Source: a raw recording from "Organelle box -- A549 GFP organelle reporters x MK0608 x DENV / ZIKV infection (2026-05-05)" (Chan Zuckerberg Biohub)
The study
Live human A549 lung adenocarcinoma cells carrying one GFP organelle marker and one mCherry virus reporter are filmed with or without dengue or Zika virus, and with MK-0608 (an inhibitor of viral genome replication) or its solvent DMSO.

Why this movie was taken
It is one of 16 fields of well B3, uninfected with 30 µM MK-0608, a drug-only control; DMSO fields (well B2) are the comparison. Nobody chose it for what it shows; fields may overlap and are not independent replicates. Top left: GFP-SEC61B (endoplasmic reticulum), maximum projection that may not span the cells' whole depth. Top right: label-free phase, one plane. Bottom left: mCherry pAL40, a dengue infection sensor; from general knowledge, such sensors are ER-anchored and move into the nucleus when cut by viral protease. Bottom right: merge, GFP green, mCherry magenta. Spinning-disk confocal, 0.353 µm per pixel, 4 frames at 0, 6, 12 and 18 h after the first; events between frames are unseen. Fixed contrast, gamma 0.7; bright parts can saturate. No bleaching, drift or focus correction.

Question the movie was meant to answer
Without virus but with MK-0608, what do cell number and shape, the ER marker and the sensor's brightness and location do over 18 h?

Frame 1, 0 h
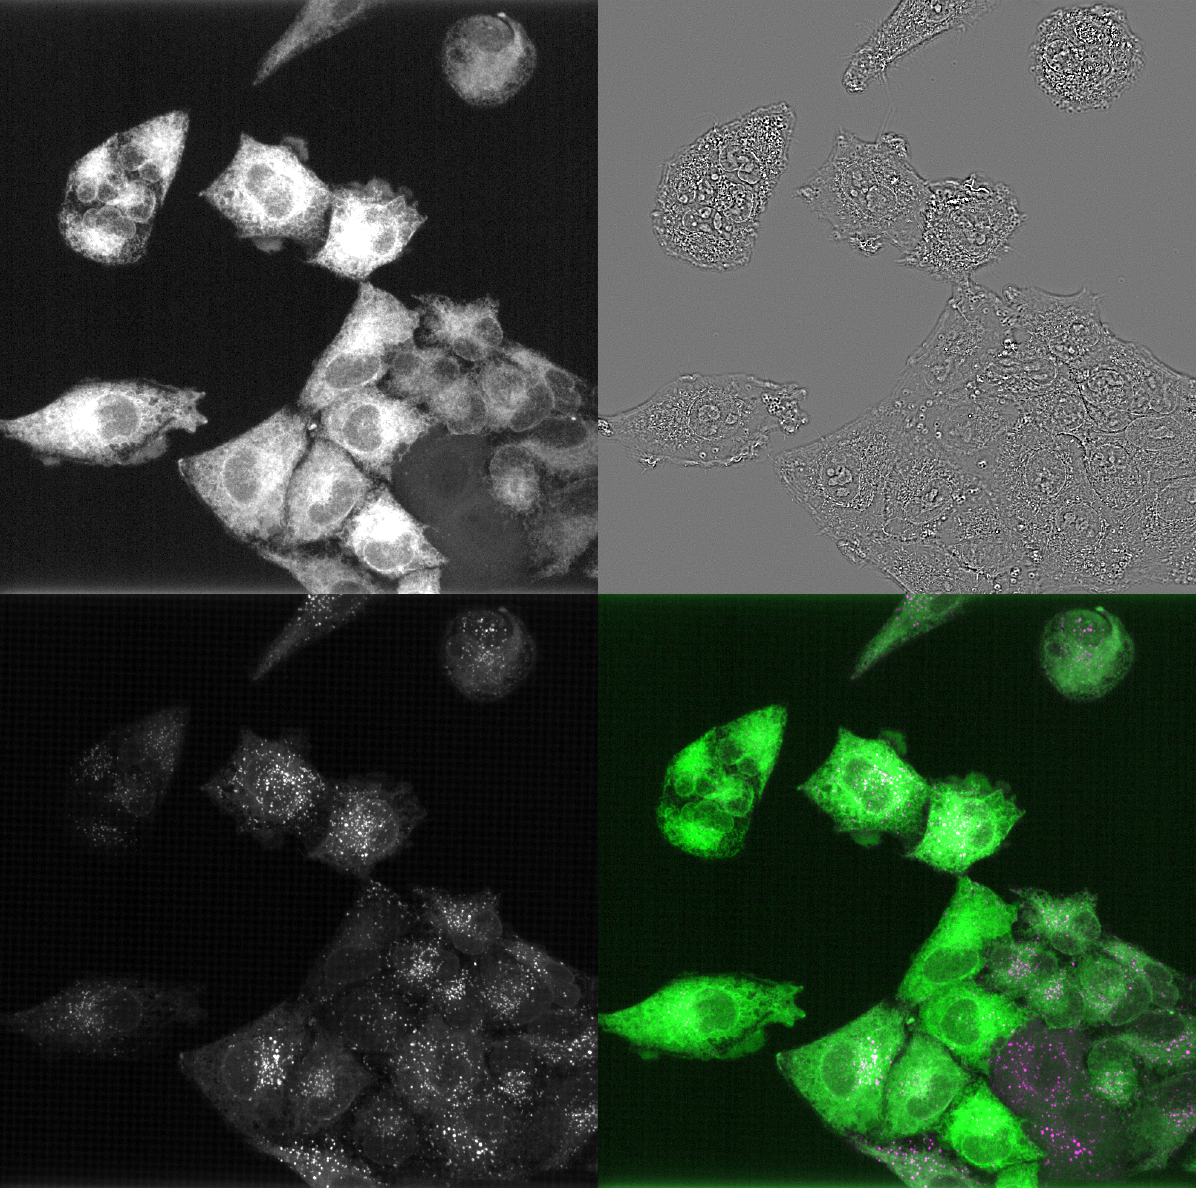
These A549 cells are running their ordinary secretory physiology without virus. SEC61B is a subunit of the translocon through which new proteins enter the ER, so GFP-SEC61B outlines a reticulum that spreads to the cell edge and continues into the nuclear envelope, seen as rims around darker nuclei. The sensor should stay ER-anchored unless viral protease releases it to the nucleus, as in a published dengue reporter of this type (PMC9640912). MK-0608, a nucleoside analogue, targets the viral RNA polymerase, so with no virus present this field tests for effects of the drug on the host cell and for false sensor activation.

At the start, a cohesive epithelial island sits beside isolated spread, polygonal or spindle-shaped cells. SEC61B level varies widely between neighbours, and one island patch, holding at least two nuclei, almost lacks it yet carries sensor, so the two reporters are expressed independently. No nucleus stands out with mCherry; a faint haze over nuclei is about as bright as over cytoplasm, which ER above and below them could supply, so the sensor looks uncleaved. However, much of the sensor signal is in puncta, often clustered beside the nucleus; these are probably lysosomes or autophagic bodies, where mCherry resists acid quenching (PMC3931630), though aggregates are possible. A compact isolated cluster holds about four ER territories, each with its own group of puncta, so it is probably four tightly packed cells; some of their nuclei have two ER-rimmed lobes. Another unit, near the upper right, is a rounded disc, perhaps of more than one cell.

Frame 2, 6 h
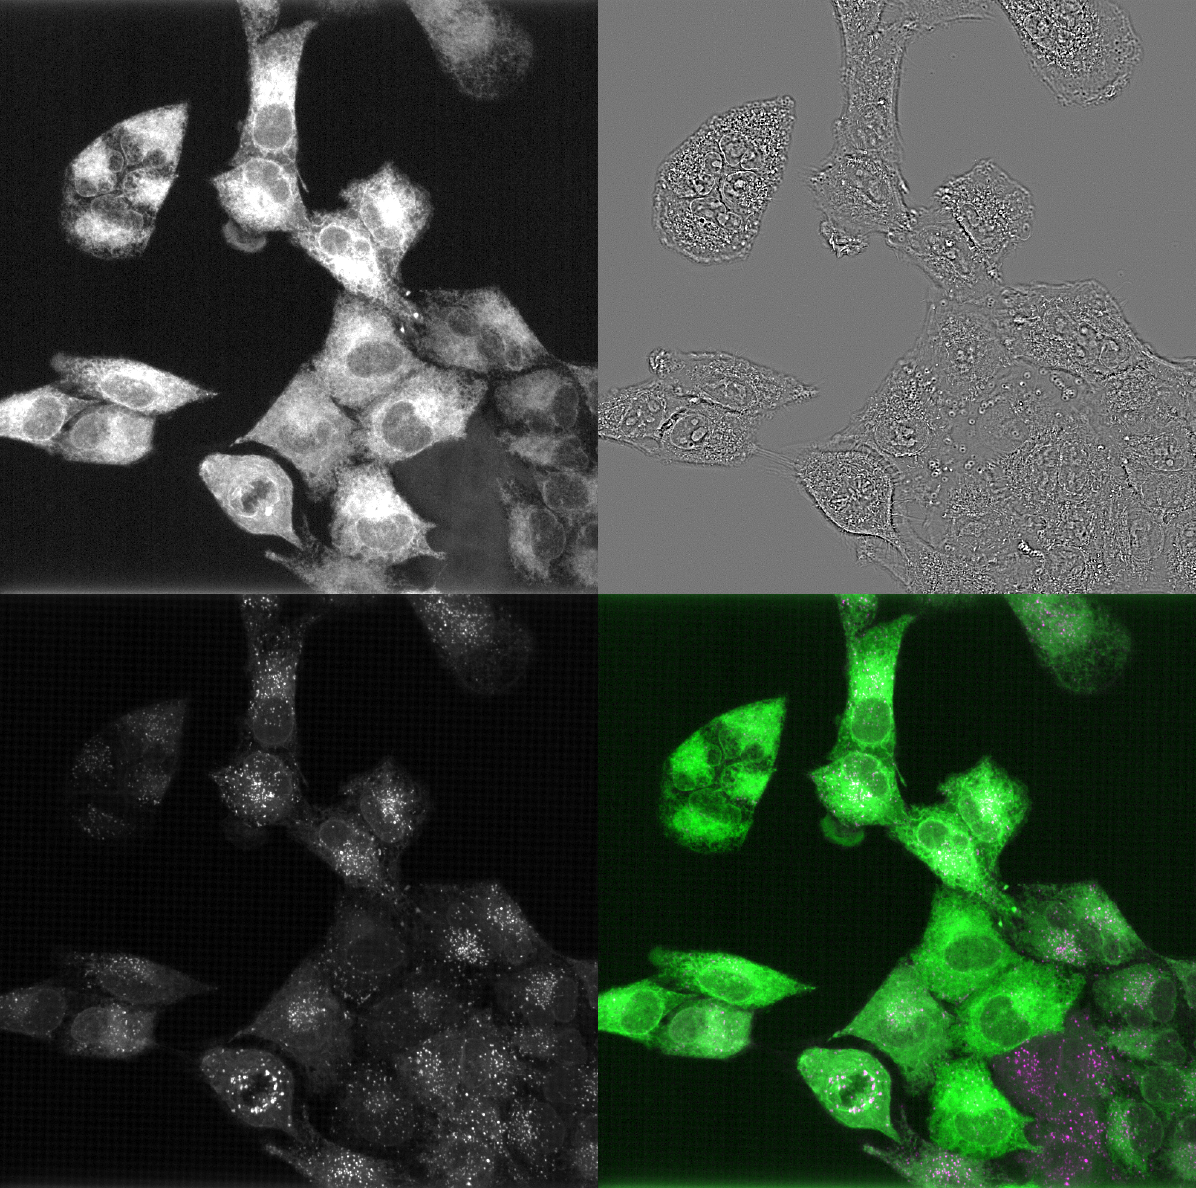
The cells are still cycling and migrating in the drug. A cell at the island's edge has entered mitosis: it has drawn in from its neighbours, its closed nuclear envelope rim is gone, and curved ER cisternae surround an irregular dark central zone, as expected when ER is kept out of the zone holding chromosomes and spindle (PMC9066052; probably prometaphase or metaphase). Its sensor puncta ring that zone and look larger, though no brighter than those of edge cells at 0 h, probably because vesicles crowd together as the cell thickens in the projection; this is not nuclear release.

Three cells now lie where one spindle-shaped cell sat beside the island, and the free pair has become part of a chain joined to the island. Division or immigration could explain either gain. The rounded disc has probably respread into the broad cell with a reticular ER margin near its former position, which argues against it having been dying.

The compact cluster has barely moved, though its lobed nuclei have shifted. Dark borders in phase now run between its nuclei, which confirms separate, tightly packed cells and not one multinucleate cell. Interphase nuclei show only the faint haze seen at 0 h, so no false sensor activation is evident.

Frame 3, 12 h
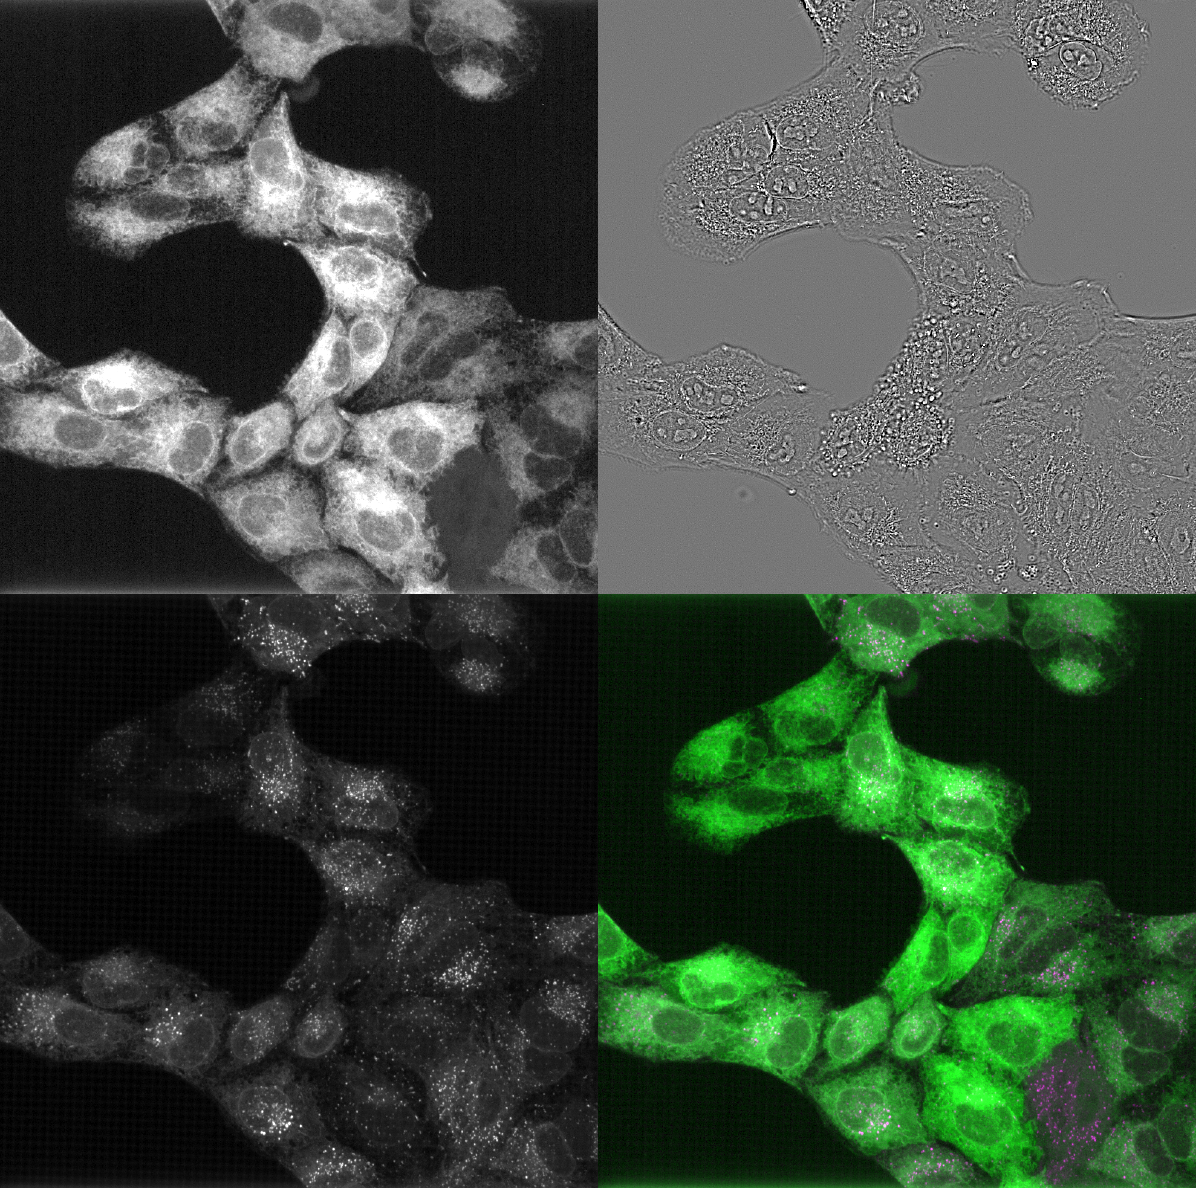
The cells kept dividing and joined up: the left-hand group now meets the island, and the chain runs unbroken into it. At the island edge, two cells seem to have been replaced by pairs of small, closely apposed cells that match them in reporter level, one pair high in SEC61B and nearly sensor-free, the other intermediate in both. These are probably daughters, still compact; round granules in phase cover this group. Similar granular compact cells occur in a drug-free DMSO field, so MK-0608 is not needed for the look. The mitotic cell is gone; two neighbouring cells with clustered bright puncta and closed nuclear rims may be its progeny, though the division itself was unseen.

The compact, sensor-poor cluster has loosened and joined the chain, its cells spreading apart. One still holds several small ER-rimmed lobes, while others now have smoother nuclei. Near the upper right, a clear border separates two cells where one broad cell was recognised before; division or two overlapping cells drawing apart could explain it.

The sensor stays in puncta and ER haze, rimming nuclei without concentrating in them. Neither growth arrest nor false activation is apparent, but only the DMSO fields can show whether proliferation is slowed.

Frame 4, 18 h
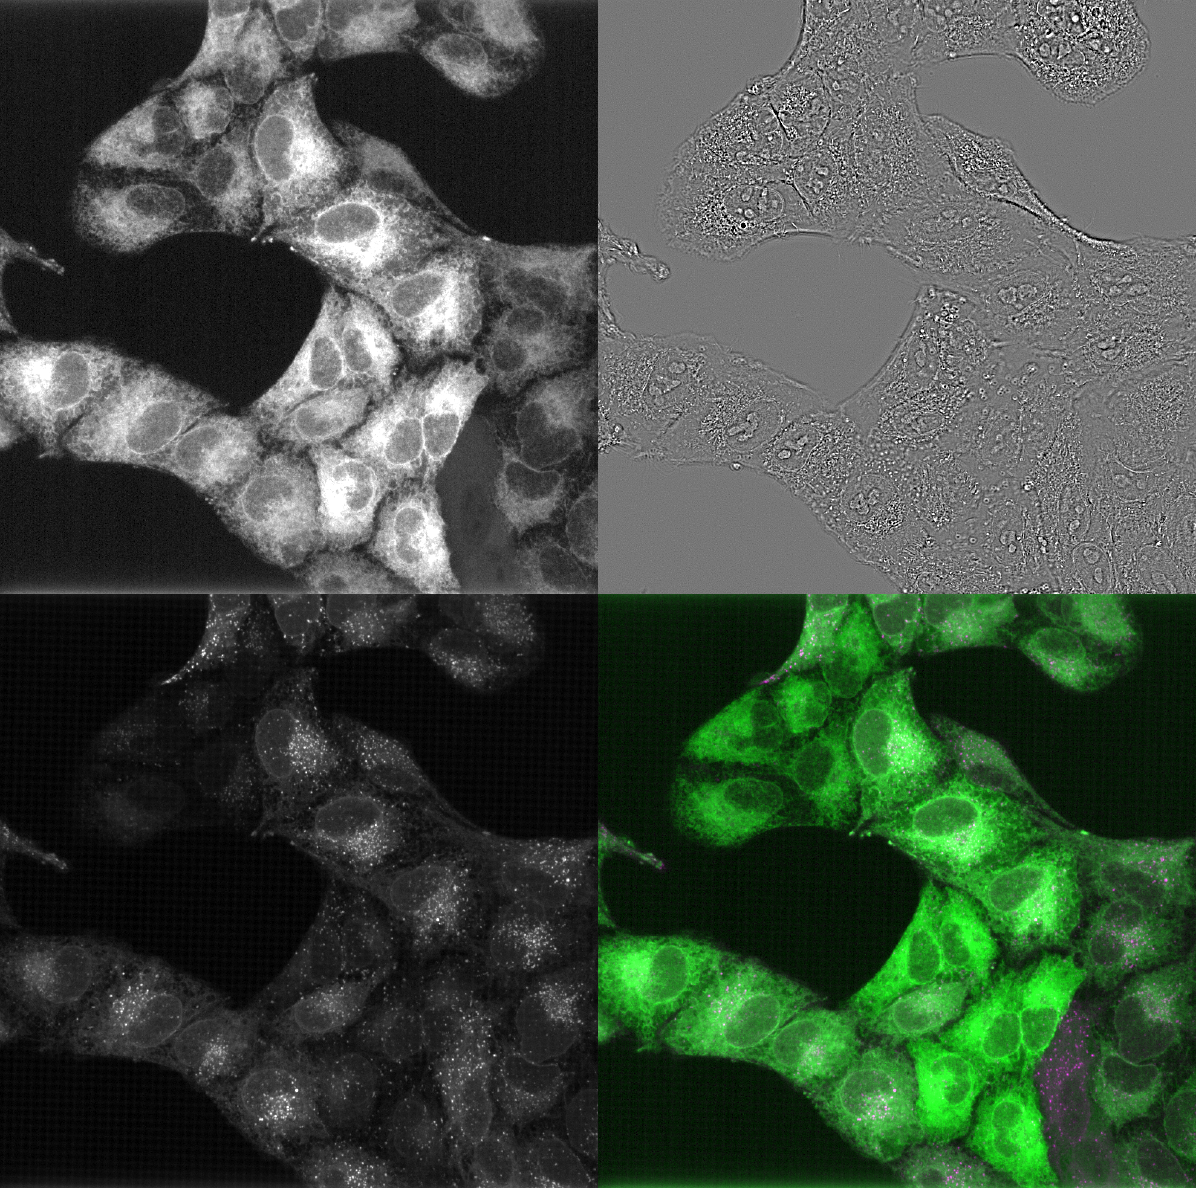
The island keeps filling in by spreading, migration and probably division in the drug. The small granular cells thought to be daughters have flattened: the SEC61B-rich, sensor-poor pair has broader bodies, though only one nucleus looks clearly larger, and the two intermediate cells have moved apart, as expected of cells leaving mitosis for interphase. Nearby, an SEC61B-rich cell with a notched nucleus has given way to two closely apposed nuclei; division is likely, but a binucleate cell is possible. A spindle-shaped, SEC61B-poor cell now trails along the chain's outer edge, its tail pointing back to the island, so it probably crawled from there.

In the once compact cluster most nuclei are now smooth ovals, but one cell still has two adjoining ER-rimmed lobes, so lobing persists in places. The cell group at the upper right is coarsely granular in phase, about as strongly as the disc there at 0 h, so this is not a new drug response.

Sensor puncta gather beside nuclei in which mCherry haze is no brighter than in the cytoplasm. The brightest puncta have dimmed by about 40% since 0 h while the cells' mean mCherry has held steady, and DMSO fields dim equally, so the drug need not be the cause. Over 18 h, MK-0608 causes no evident ER collapse, widespread death or false activation here.

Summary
Without virus, these A549 cells behave as a motile, dividing epithelium. GFP-SEC61B marks a continuous ER from cell edge to nuclear envelope, and the sensor should stay tethered there because no viral protease is present to cut it.

At 0 h a cohesive island sat beside isolated cells and one compact cluster of about four cells. By 6 h one island cell was in mitosis, with its nuclear rim gone and ER surrounding a dark chromosome and spindle zone. Spindle-shaped and polygonal cells had begun to link up. By 12 h the groups formed a continuous network, and two matched pairs of small, compact cells appeared, probably daughters. By 18 h these had flattened and spread, as expected of cells entering interphase, and the sheet had filled in further.

SEC61B level varied strongly between cells throughout, and one SEC61B-poor island patch kept its sensor puncta at every time point, so differing reporter expression persisted. No division was seen from start to finish.

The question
Partly answered. Cell-covered area rises from about 49% to 66% of the field, and nuclei countable by eye from about 28 to 34 (approximate at edges and in dim cells), through division (mitosis at 6 h, probable daughters at 12 h) and probably immigration. Covered area grew 1.35-fold here and about 1.45-fold in two other MK-0608 fields, against 1.3–1.4-fold in three DMSO fields, so no slowing of spread is evident; this is one well each, fields may overlap, and area is not division rate. The ER marker stays reticular and perinuclear, with steady mean brightness. The sensor stays in puncta and faint haze. Haze over interphase nuclei is about as bright as over cytoplasm at 0 and 18 h, with overlapping values in DMSO, so false activation is not evident, though a small freed fraction cannot be excluded. The brightest puncta dim by about 40% over 18 h, and DMSO fields dim by 37–44%, so this is not specific to the drug. Mean mCherry holds steady, so bleaching alone explains it poorly; dispersal of puncta, focus or flattening could contribute.

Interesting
1. The sensor concentrates in puncta beside nuclei, more than expected of a purely ER-anchored protein, and does so in DMSO too. These could be lysosomes or autophagic bodies holding acid-resistant mCherry, which lysosomal proteases can free from its fusion partner (PMC3931630), or aggregates. The pattern is clear, its identity unknown. LAMP1 or LC3 labelling and bafilomycin would test this.

2. In the upper-left cluster, several small ER-rimmed lobes at 0–12 h gave way to mostly smooth ovals by 18 h, with one cell still bilobed. Lobed nuclei may remodel after mitosis or as crowded cells spread, or cells may have rearranged; moderate to low confidence, because individual cells cannot be followed across 6 h gaps. H2B and lamin labels filmed every few minutes, in drug and DMSO, would decide.

3. Coarse phase granules cover compact cells, including the probable daughters at 12 h, and fade as these flatten. A DMSO field shows the same look at 0–6 h, fading by 12 h, so the drug is not required. Surface blebs, cell thickness, lipid droplets or vacuoles could produce it. Related 2′-C-methyl nucleotides can stall the mitochondrial RNA polymerase in vitro (PMC3499576), but nothing here reports mitochondria. Membrane and BODIPY staining would identify the granules; respiration measurements against DMSO would test the drug.

